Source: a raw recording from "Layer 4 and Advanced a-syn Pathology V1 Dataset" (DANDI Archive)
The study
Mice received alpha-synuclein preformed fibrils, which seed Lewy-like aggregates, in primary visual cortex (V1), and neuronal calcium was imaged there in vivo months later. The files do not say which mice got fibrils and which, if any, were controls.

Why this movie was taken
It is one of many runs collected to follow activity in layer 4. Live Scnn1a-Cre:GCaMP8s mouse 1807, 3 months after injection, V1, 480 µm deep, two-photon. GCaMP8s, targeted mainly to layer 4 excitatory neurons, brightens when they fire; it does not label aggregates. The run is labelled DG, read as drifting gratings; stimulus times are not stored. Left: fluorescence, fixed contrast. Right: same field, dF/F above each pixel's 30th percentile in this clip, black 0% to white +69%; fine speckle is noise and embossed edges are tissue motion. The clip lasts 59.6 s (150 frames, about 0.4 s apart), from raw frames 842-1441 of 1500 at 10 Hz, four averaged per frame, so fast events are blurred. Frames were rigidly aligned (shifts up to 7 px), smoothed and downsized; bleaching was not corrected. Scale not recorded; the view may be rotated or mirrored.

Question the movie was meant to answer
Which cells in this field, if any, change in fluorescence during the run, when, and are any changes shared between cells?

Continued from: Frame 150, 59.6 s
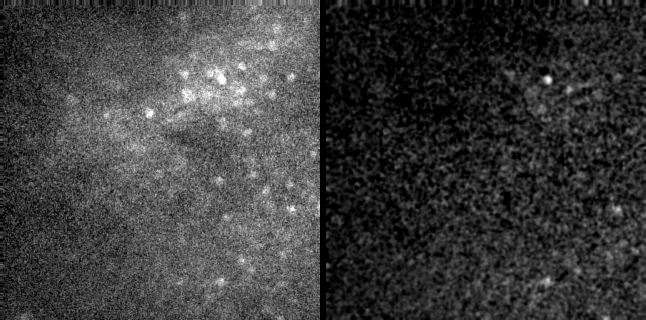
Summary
Layer 4 excitatory neurons receive thalamic and local cortical input and pass signals mainly to layer 2/3. When they spike, calcium enters and brightens GCaMP8s, and the signal falls as calcium is cleared. From a mostly quiet start, activity here was sparse and changed hands within seconds. One member of the bright pair rose at 0.4-2.0 s; both were raised by 7.6 s, and the stronger one flared again at 10.8 s. An edge soma was raised repeatedly until about 21 s. Another cell then became the most persistent: it burst at 17.6 s, returned at 24.4 and 28.4 s, stayed active almost continuously from 30.4 to about 41 s, and returned at 46.8-49.2 s. A soma just past the dim patch was active in bouts from 25 to 33 s. Cells beside the isolated bright soma took over around 50.4-50.8 s, an edge soma at 51.6-53.6 s, and a third soma adjoining the pair from 55.2 s. The whole field also rose and fell by a similar fraction in labelled and sparsely labelled tissue, with a regular component at 4.0 s.

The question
Partly answered. Individual cells do change. The clearest is the cell that burst at 17.6 s, which stands well above its surroundings at 35.6 and 48.4 s and stays high as the background falls at 48.8 s. Some changes are shared. Three cells jump together at 30.4 s. A soma beyond the dim patch and a more distant one rise together around 23, 35.6, 39.6 and 43.2 s. The first of these, the soma beside the dim patch and an edge soma tend to rise at a fixed point in the field's 4 s cycle, more regularly than spots without cells do. The most persistent cell does not follow that rhythm, and no stable group including it is shown. Without stimulus times or injection status, the rhythm cannot be tied to a grating and no effect of alpha-synuclein can be judged.

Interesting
1. The field's brightness has a 4.0 s rhythm, about 8% from crest to trough, and four of five other runs from this dataset show one at 3.9-4.0 s. Gratings repeated at that interval are the likeliest cause, but an acquisition effect is not excluded. Gratings drive strong, spatially coherent neuropil signals in mouse V1 (PMC5519560), and they also change apparent GFP fluorescence there through blood absorption, though by far less than this (PMC12119086). Confidence is high that the rhythm exists, moderate that it follows the stimulus. Stimulus times and a calcium-insensitive label would test it.

2. The cell that burst at 17.6 s re-engaged at irregular intervals rather than every 4 s. It may prefer one of several gratings, receive strong local input, follow arousal or be unusually excitable. I am fairly confident that it recurs, not why. Stimulus-aligned traces over many trials, then targeted patch recording, would help separate these.

3. Cells in the bright cluster often diverged, as at 32.8 s, when one pair member reached 56% and its neighbour barely rose. This could reflect different tuning or inputs, consistent with the mixed orientation preferences of neighbouring neurons in mouse V1 (PMC5078743). Confidence is moderate early in the run and lower after 50 s, when the imaged plane probably shifted in depth and may have favoured the third cell. Demixed traces, tuning curves and imaging of adjacent planes would test it.

